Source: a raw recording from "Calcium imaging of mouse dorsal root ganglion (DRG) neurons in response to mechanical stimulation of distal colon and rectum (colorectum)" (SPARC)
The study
The authors keep mouse colorectum, spinal nerves and T12 to S1 DRGs connected ex vivo, stimulate the colorectum mechanically (distension, mucosal shear) and chemically, and image the ganglia to characterise colorectal afferents and locate them among the DRGs.

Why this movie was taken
It is one of many recordings, collected ganglion by ganglion to find neurons responding to colorectal stimuli; nobody chose it for its content. It shows the T13 DRG of a female mouse, 21.7 weeks, zymosan group (not explained in the record). VGLUT2-Cre drives GCaMP6f (brighter when calcium rises) in sensory neurons; only a small share of a ganglion's neurons serve the colon. Judging from the file name, the stimulus is probably graded distension (15 to 60 mmHg); onset times are not recorded. Top: widefield fluorescence, reduced in size. Bottom: same field, aligned, each spot's rise over baseline relative to its surroundings (black none, white 4%), lightly smoothed; field-wide changes are hidden, and focus shifts, movement or debris can light it up. Rings or crescents during shifts are probably dust. 175 frames, 0 to 34.8 s, one frame in 12 kept, so brief events can be missed. The scale is unknown; the record's pixel size and frame rate do not fit this file.

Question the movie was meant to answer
Do any neurons in this ganglion change calcium during colorectal stimulation, and if so which and when?

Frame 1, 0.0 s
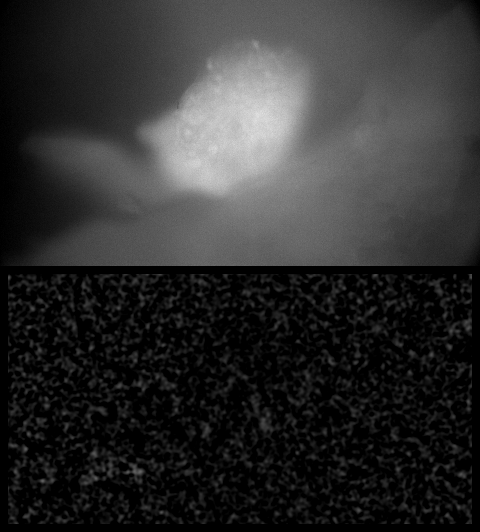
The T13 ganglion is at rest, or close to it, with no neuron clearly signalling. It is the bright oval body, packed with sensory neurons whose VGLUT2-Cre-driven GCaMP6f glows at resting calcium; a few rounded cell bodies stand out along one margin, while the rest blur together under widefield light. The dimmer strand beside it is probably a nerve or root.

Each DRG neuron sends one axon branch to the periphery and another to the spinal cord. In colorectal afferents, stretch opens mechanosensitive channels in the gut-wall endings, and spikes travel up the nerve. When they invade the soma, voltage-gated calcium channels open, GCaMP6f binds the calcium and the cell brightens within a fraction of a second, then fades more slowly as calcium is pumped out. The stimulus, probably graded distension, asks which cells do this and at what pressure. Thoracolumbar colonic afferents are known to be sparse, so few or no responders would be unsurprising.

The change map holds mostly fine noise. Two faint patches over the ganglion's lower half are too weak to call active neurons, and another lies outside it, beside the strand, where slight tissue movement is likelier than somatic calcium.

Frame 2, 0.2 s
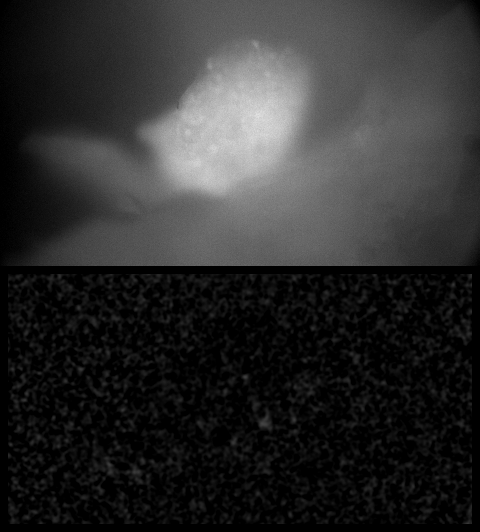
The ganglion stays essentially at rest: no neuron shows a clear calcium rise over these 0.2 s. The wider flicker has quietened, and the patch beside the strand has largely faded along with one of the two inside the ganglion. Loss that quick, in signals that weak, fits noise or slight tissue settling better than somatic calcium, which is usually pumped out more slowly.

The other patch, deep in the ganglion's lower half and away from the margin where single somata stand out, persists in the same place and looks slightly more compact. At roughly 1% above baseline, it is no brighter than before, so it is not a response. It could be a neuron with mildly raised calcium, perhaps from sparse spontaneous firing, blurred by out-of-focus tissue; a small local shift in focus would look much the same. A steep rise and slower decay at this spot would favour a neuron.

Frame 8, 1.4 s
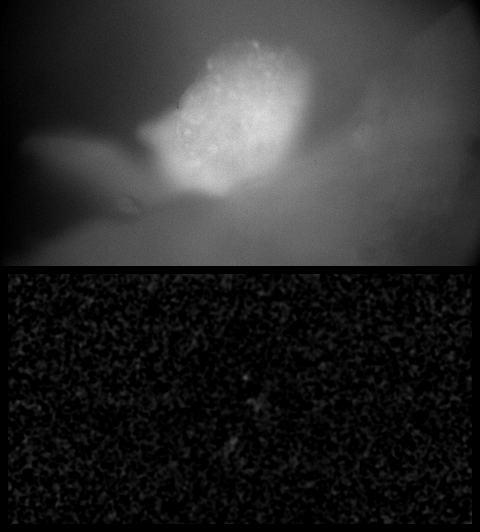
The ganglion still shows no clear stimulus response, but its faint signals have moved to new places. The deep patch I was following in the lower half dims over about 0.6 s and is gone by about 1 s. That decay is slow enough for calcium being pumped out, but no steep rise preceded it, so it remains unproven as a neuron.

As it fades, a weak elongated patch appears near the ganglion's lower end and persists, and another irregular one follows in the middle. Both are diffuse, at under 1%. The ganglion barely moves during these frames, so weak firing in somata blurred by overlying tissue is about as likely as a small local change of focus.

A compact spot near the ganglion's centre is the better candidate. It was faintly present at 0.2 s, dropped into the noise, then returned at the same place at about 1%. A neuron firing sparsely could do this, but so could a bright cell moving in and out of focus. A further rise confined to that spot would favour firing.

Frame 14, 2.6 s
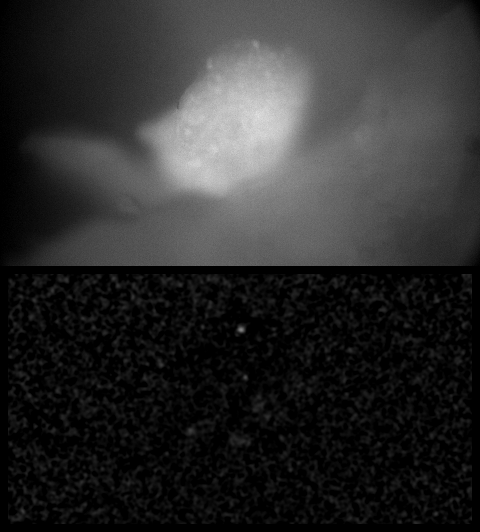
One spot near the ganglion's upper end now behaves like a sensory neuron starting to fire, the strongest candidate so far. It emerges around 2.2 s, is brighter at 2.4 s and brighter again at 2.6 s, reaching roughly 2% while staying compact and about the size of a soma. A climb over about 0.4 s suits several spikes adding calcium faster than the cell can clear it. A bright cell drifting into focus could also do this, so a slower decay in place would strengthen the case. With no recorded onset, I cannot say whether colorectal stretch drove it.

The central spot brightens only briefly, to about 1.3% near 1.6 s, and then eases, which would suit a few spikes but is too weak to prove. A fainter spot, under 1%, strengthens beside bright somata in the lower ganglion. In two other recordings of this ganglion the same place carries large calcium transients, so it is probably a neuron firing sparsely. The lower-end patch, briefly more compact, spreads out again. The ganglion holds its position throughout, so general tissue movement is an unlikely source of these changes.

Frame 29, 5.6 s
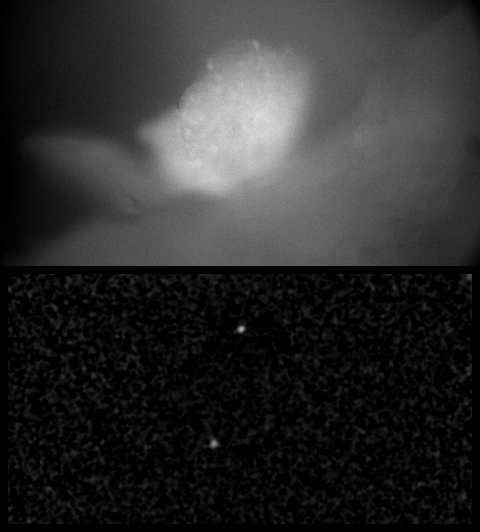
A second neuron, near the ganglion's lower end, now probably joins the upper one in firing. A weak signal, under 1%, sits there from about 3.6 s, then climbs steeply from 5.2 s to about 2% by 5.6 s, at a site not among my earlier candidates. Sparse spikes giving way to a burst would do this, each spike opening voltage-gated calcium channels in the soma.

The upper cell gives the decay I was waiting for: it peaks around 3.2 to 3.4 s, dims in place until about 5.0 s without reaching baseline, then brightens again by 5.6 s. Calcium clearance after one bout of spikes, followed by another, explains this better than drift.

Both cells rising together could reflect shared input, perhaps gut-wall stretch, but coincidental spontaneous firing remains possible. The surrounding tissue stays quiet, which argues against a shared focus change. The central spot fades gradually in place and is gone by about 3.8 s, a course that suits slow calcium clearance, though it was too weak to settle. The diffuse patches are gone a little earlier.

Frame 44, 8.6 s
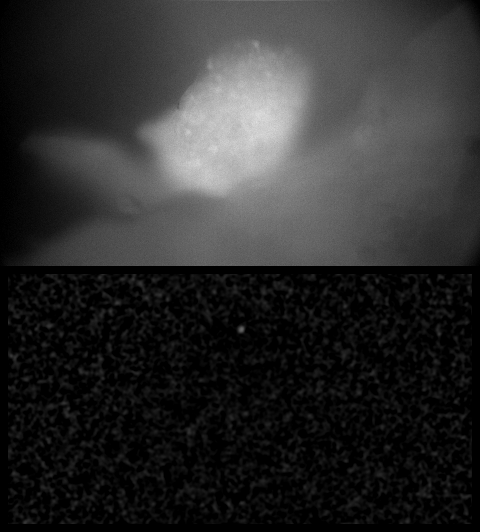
The lower-end neuron has completed a whole calcium transient, while the upper one is still winding down from its second bout. The lower cell holds near its peak from 5.6 to about 7.2 s, halves by 7.6 s, is barely visible at 7.8 s and is lost in the noise by 8.2 s. Its rise within about 0.4 s, hold of about 1.5 s and fall in place suit a spike train followed by calcium clearance, as its pumps outpace entry. This supports calling it a neuron.

The upper cell stays bright until about 7.4 s, then fades to roughly 1.5% by 8.6 s, still above baseline. It probably fired longer, took in more calcium or clears it more slowly. The two cells' separate time courses, with quiet tissue between them, make a shared focus shift less likely.

Their overlap could still reflect common gut-wall input, but their different endings and the upper cell's earlier solo bout fit independent firing equally well. No further neuron clearly joins in.

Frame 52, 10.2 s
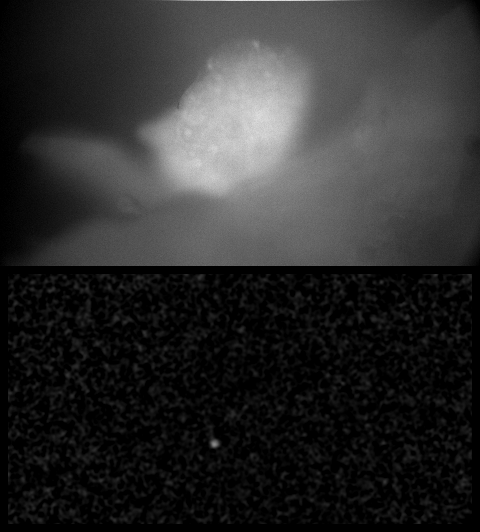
The lower-end neuron is firing again as the upper cell falls nearly quiet. The lower cell is within the noise at 9.0 s, faint but compact at 9.4 s, then climbs in place to roughly 2% by 10.2 s and has not clearly peaked. The signal is centred exactly where it was at 5.6 s, so this is the same cell, active again after clearing its calcium. The rise takes about 0.8 s, slower than the earlier one, which suits spikes arriving at a modest rate so that entry only gradually outpaces clearance.

The upper neuron drops to about 1% by 9.2 s, pauses there, and is just above the noise at 10.2 s. A fall lasting almost three seconds is longer than the one to two seconds GCaMP6f usually takes to recover in mouse DRG somata [PMC6513768], so a few late spikes probably slowed it.

One cell rising while the other clears weakens the case for shared timing, and with it for a shared focus shift. Stretch could still drive both, since colonic afferents are known to differ in threshold and adaptation, but spontaneous firing fits equally well.

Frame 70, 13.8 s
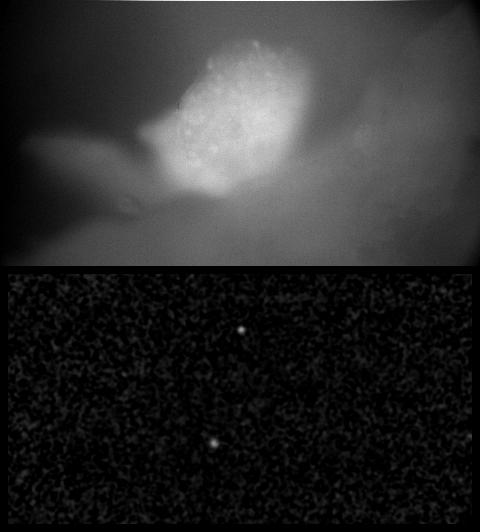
The lower-end neuron reaches its strongest calcium level so far and then keeps a smaller signal without returning to rest, so its firing has probably slowed rather than stopped. It climbs to about 3.5% by 10.8 s, still holds near that at 11.4 s and has more than halved by 12.0 s. Its first transient vanished into the noise, whereas this one stays between about 1.5 and 2.2% to 13.8 s, which suggests spikes still admit enough calcium to balance clearance. The level dips at 12.0 and 13.0 s and recovers each time by more than the noise, so short bursts are the likeliest reason.

The upper neuron, quiet since about 11 s, starts a third bout: a compact signal reappears at its site by 12.8 s and reaches nearly 2.5% by 13.8 s. It returns while the lower cell fluctuates on its plateau, so a shared focus shift is again unlikely. Repeated bouts at different times resemble ongoing, largely independent firing, though stretch could still drive either cell. No other neuron clearly joins.

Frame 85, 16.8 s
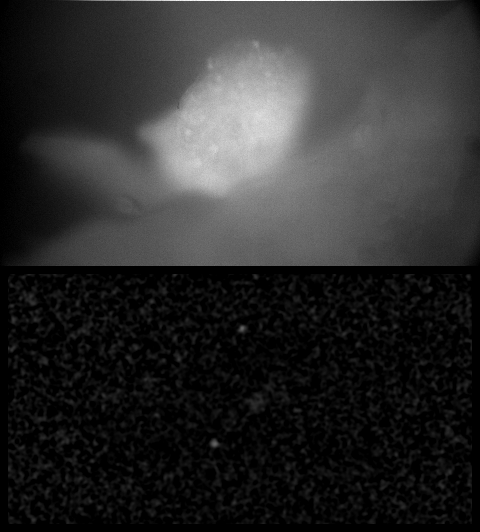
The two active neurons keep firing in separate bouts. The lower-end cell dims from 14.0 s, is barely visible at 14.8 s and lost in noise by 15.0 s, so the plateau I described earlier did end in clearance. By 15.6 s it is back at the same site, and it stays between about 1 and 1.5% through 16.8 s, probably because a new, modest spike train is readmitting calcium.

The upper cell remains bright while the lower one is silent, then fades to just under 1% by 16.4 s and rises again to about 1.5% by 16.8 s. These opposed changes again favour independent firing. Steady gut-wall stretch could sustain repeated bouts, but so could spontaneous activity, and no onset is recorded.

A diffuse patch, under 1%, appears mid-ganglion by 14.4 s and persists. It lies where an irregular patch came and went in the first three seconds, and the somata keep their position and sharpness, so a focus shift does not explain it well. A deep neuron blurred by scatter is likelier, but its outline cannot be resolved, so I do not count it as a responder.

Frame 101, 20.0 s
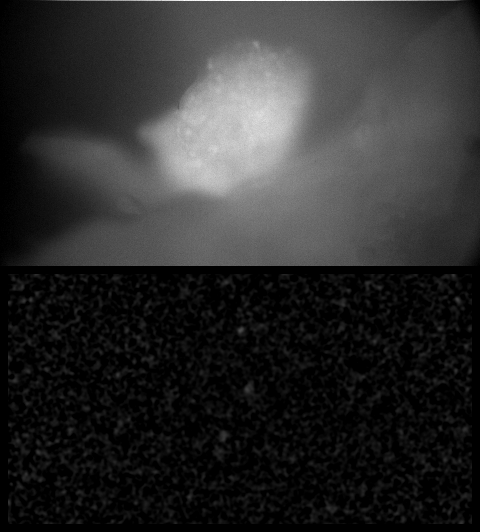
Both active neurons fall quiet together, the first clear pause since the upper cell began firing. The upper cell's return peaks near 17.0 s at about 1.6% and is in the noise by about 18 s, as a few spikes would leave it. The lower-end cell peaks at nearly 2% at 17.0 s, dims in place and is lost in noise by 17.8 s, as expected when spikes stop and pumps clear the remaining calcium. The ganglion is then almost silent for about a second. Easing gut-wall stretch could quiet both cells, but so could overlapping gaps in independent firing.

The upper cell shows a trace from about 18.6 s that reaches roughly 1% by 20.0 s, perhaps sparse spikes. Two irregular patches, both under 1%, also appear near the centre and in the lower ganglion from about 19 s. The lower one lies clearly beside the lower-end neuron's site, so I do not count it as that cell firing again. The ganglion keeps its position and sharpness, so weak firing in out-of-focus cells is likelier than movement, but neither patch is yet proven. The diffuse mid-ganglion patch declines slowly and is gone by about 19.5 s.

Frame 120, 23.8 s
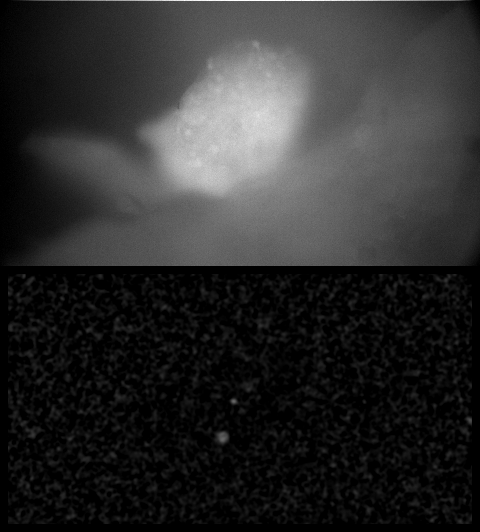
A third neuron, in the lower ganglion, is now firing while the upper cell stays silent. Its signal is faint at 22.0 s, compact by 22.6 s, reaches about 2% at 23.2 s and eases to roughly 1.5% by 23.8 s as a round spot. This climb of about a second suits a modest spike train whose calcium entry outpaces clearance. It is centred about two spot-widths from the lower-end neuron, far more than the ganglion has shifted, so it is a separate cell. Its broader glow suggests a larger or deeper soma. It arises where the irregular lower patch stood at 20.0 s, so that patch was probably a weak burst of the same cell.

The upper cell's faint trace dies away by about 21.2 s, so its next bout never developed. A smaller spot near the centre emerges from about 23.0 s and reaches about 1.5% by 23.8 s, perhaps another neuron beginning to fire. The sharp point outside the ganglion at 20.6 s lasts one frame and is probably a camera artefact. Cells firing at different times favour independent activity, though stretch could still drive them.

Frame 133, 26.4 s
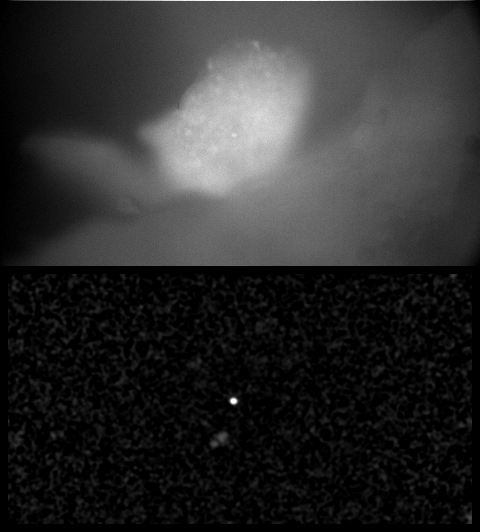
A neuron near the ganglion's centre now probably gives the strongest calcium response of the movie. It brightens in place to nearly 4% by 24.6 s, dips slightly at about 25.0 s, then saturates the 4% scale from about 25.4 s onward and is still high at 26.4 s. The cell also becomes distinct in the unprocessed fluorescence, where it is still climbing at 26 s, so its true rise exceeds 4%. A climb over about three seconds in two steps suits a sustained spike train, with calcium entry outpacing clearance and a brief slackening midway. Its small, sharp outline, only a little narrower than the upper neuron's, suggests a small soma near focus; debris could also look sharp, but would be less likely to rise in steps at a fixed place. Newly recruited firing fits gut-wall stretch reaching a threshold, though spontaneous firing could look the same.

The lower neuron stays active, peaking again near 1.8% at 25.2 s and easing to about 1.2%. Beside it the lower-end neuron fires a brief, weak bout at its own site, from 25.8 to 26.6 s and peaking at about 1.4%. The two glow side by side, confirming that they are separate cells. The upper cell stays silent.

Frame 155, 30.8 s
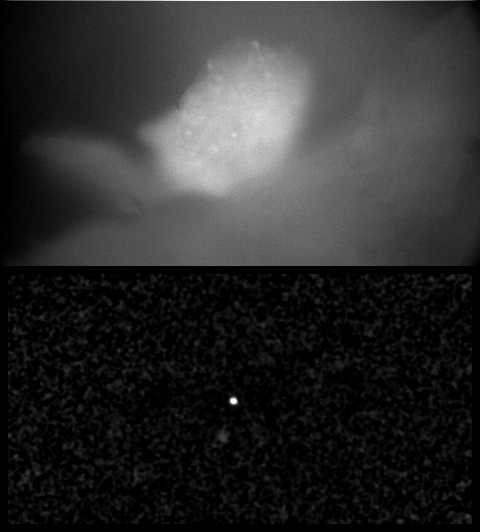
The central neuron holds its signal without visible decay for more than four seconds, so it must still be firing fast enough for calcium entry to match clearance. The change map saturates at 4%, but the unprocessed fluorescence levels off by about 27 s and then only ripples, as a steady spike train would make it. A bright particle that settled there could also stay bright. However, another recording of this ganglion at the same focal level, during mucosal shear, shows the same spot glowing, clearing over several seconds, rising again and clearing to the same low baseline. A settled particle would not do that, so this is very probably a small neuron in sharp focus.

The lower neuron clears much of its calcium, fading from 27.2 s and reaching the noise at about 28.4 s, while the lower-end cell beside it is already quiet. A weak signal returns at the lower neuron's site from about 28.8 s, reaches about 1.2% by 29.4 s, dips at 30.0 s, and is back by 30.6 s. It is probably a few spikes at a time. The upper cell stays silent.

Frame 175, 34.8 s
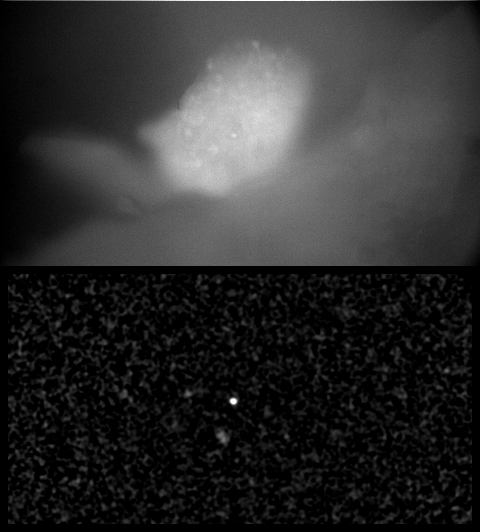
The lower neuron fires another bout as the recording ends, so its weak signal at 30.8 s was probably a few spikes. It eases to under 1% at 31.2 s, climbs from 31.6 s and becomes compact at just over 2% by 33.4 to 34.2 s, as expected when spikes gradually bring in calcium faster than it is pumped out. By 34.8 s it is down to about 1.7%, perhaps the start of clearance, although the last frame is noisier.

The central neuron stays saturated and sharp to the end, more than nine seconds without visible decay. Firing must therefore continue, which fits a slowly adapting afferent under lasting drive or a cell with steady ongoing activity. A faint compact spot emerges from about 33.8 s beside a bright soma near the margin and reaches about 1.5%. It could be another neuron starting to fire, but the recording stops too soon to tell.

The upper cell stays silent. Overall, four neurons showed calcium signals, three in repeated bouts and the central one in a single sustained rise, with largely independent timing. Without stimulus times, none can be called a colorectal responder.

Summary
The T13 ganglion holds many sensory neuron somata, each linked by one axon to peripheral tissue and spinal cord. Spikes invading a soma admit calcium through voltage-gated channels; GCaMP6f brightens, then dims as calcium is cleared. Here most somata show no detectable local change, while four fire. The upper neuron rises from 2.2 s, peaks near 3.3 s, fires again from 5.2 s with a decay lasting until about 10.8 s, and has a third bout from about 12.8 s to 17.8 s. The lower-end neuron fires strongly at about 5.2 to 8 s and 9.2 to 15 s, peaking near 3.5% at 10.8 s, then more weakly until 17.8 s, with a brief bout at 26 s. A separate neighbour is weakly active near 20 s, fires from 22 s to about 28 s, and fires again to the end. A small central neuron rises from 23 s, saturates the scale from about 25.4 s and stays high to the end.

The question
The movie answers this partly. Four neurons change calcium: the upper one (2.6 and 13.8 s), the lower-end one (5.6, 10.8 and 13.8 s), its neighbour (23.2 and 33.4 s) and the central one (from 23.8 s). The neighbour is a separate cell, because both glow side by side at 26.2 s. The central signal never decays here, so it could be mistaken for a particle, but in another recording of this ganglion, during mucosal shear, the same spot rises and clears like a neuron. Several fainter, diffuse patches may be deeper cells. Whether colorectal stimulation drove any of them cannot be told: onset times are missing, bouts are not synchronised, and no clear pre-stimulus baseline exists. Field-wide changes are hidden and brief events may be missed.

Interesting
1. The lower-end neuron is active in three recordings of this ganglion, two probably with distension and one with shear, and the central neuron is active here and with shear. The upper neuron fires clearly only here. Cells that respond to both stimuli are a known colorectal class, and cells that respond only to distension another [PMC6513768], but ongoing firing unrelated to the gut fits the first two as well, especially as both are already bright when the shear recording starts. I am fairly sure of the activity, unsure of the cause. Logging pressure, recording without stimulation, and cutting the colonic nerve would separate these.

2. The lower-end neuron and its neighbour are mostly active one after the other, with a brief overlap at 26 s. This is probably chance. Colonic inflammation raises gap-junction coupling among satellite glia in mouse DRGs [PMC4602093], but zymosan has been described as a non-inflammatory model of colorectal hypersensitivity [PMC3477568], and coupling would predict near-simultaneous firing. Higher-resolution imaging, a gap-junction blocker and comparison with untreated mice would test it.

3. The upper neuron's second bout clears over more than three seconds, the lower-end cell's first within about one. GCaMP6f in mouse DRG somata usually recovers within one to two seconds [PMC6513768], so the upper cell probably kept firing sparsely; slower calcium clearance is the alternative. Electrically evoking identical spike trains in both while imaging every frame would distinguish these.

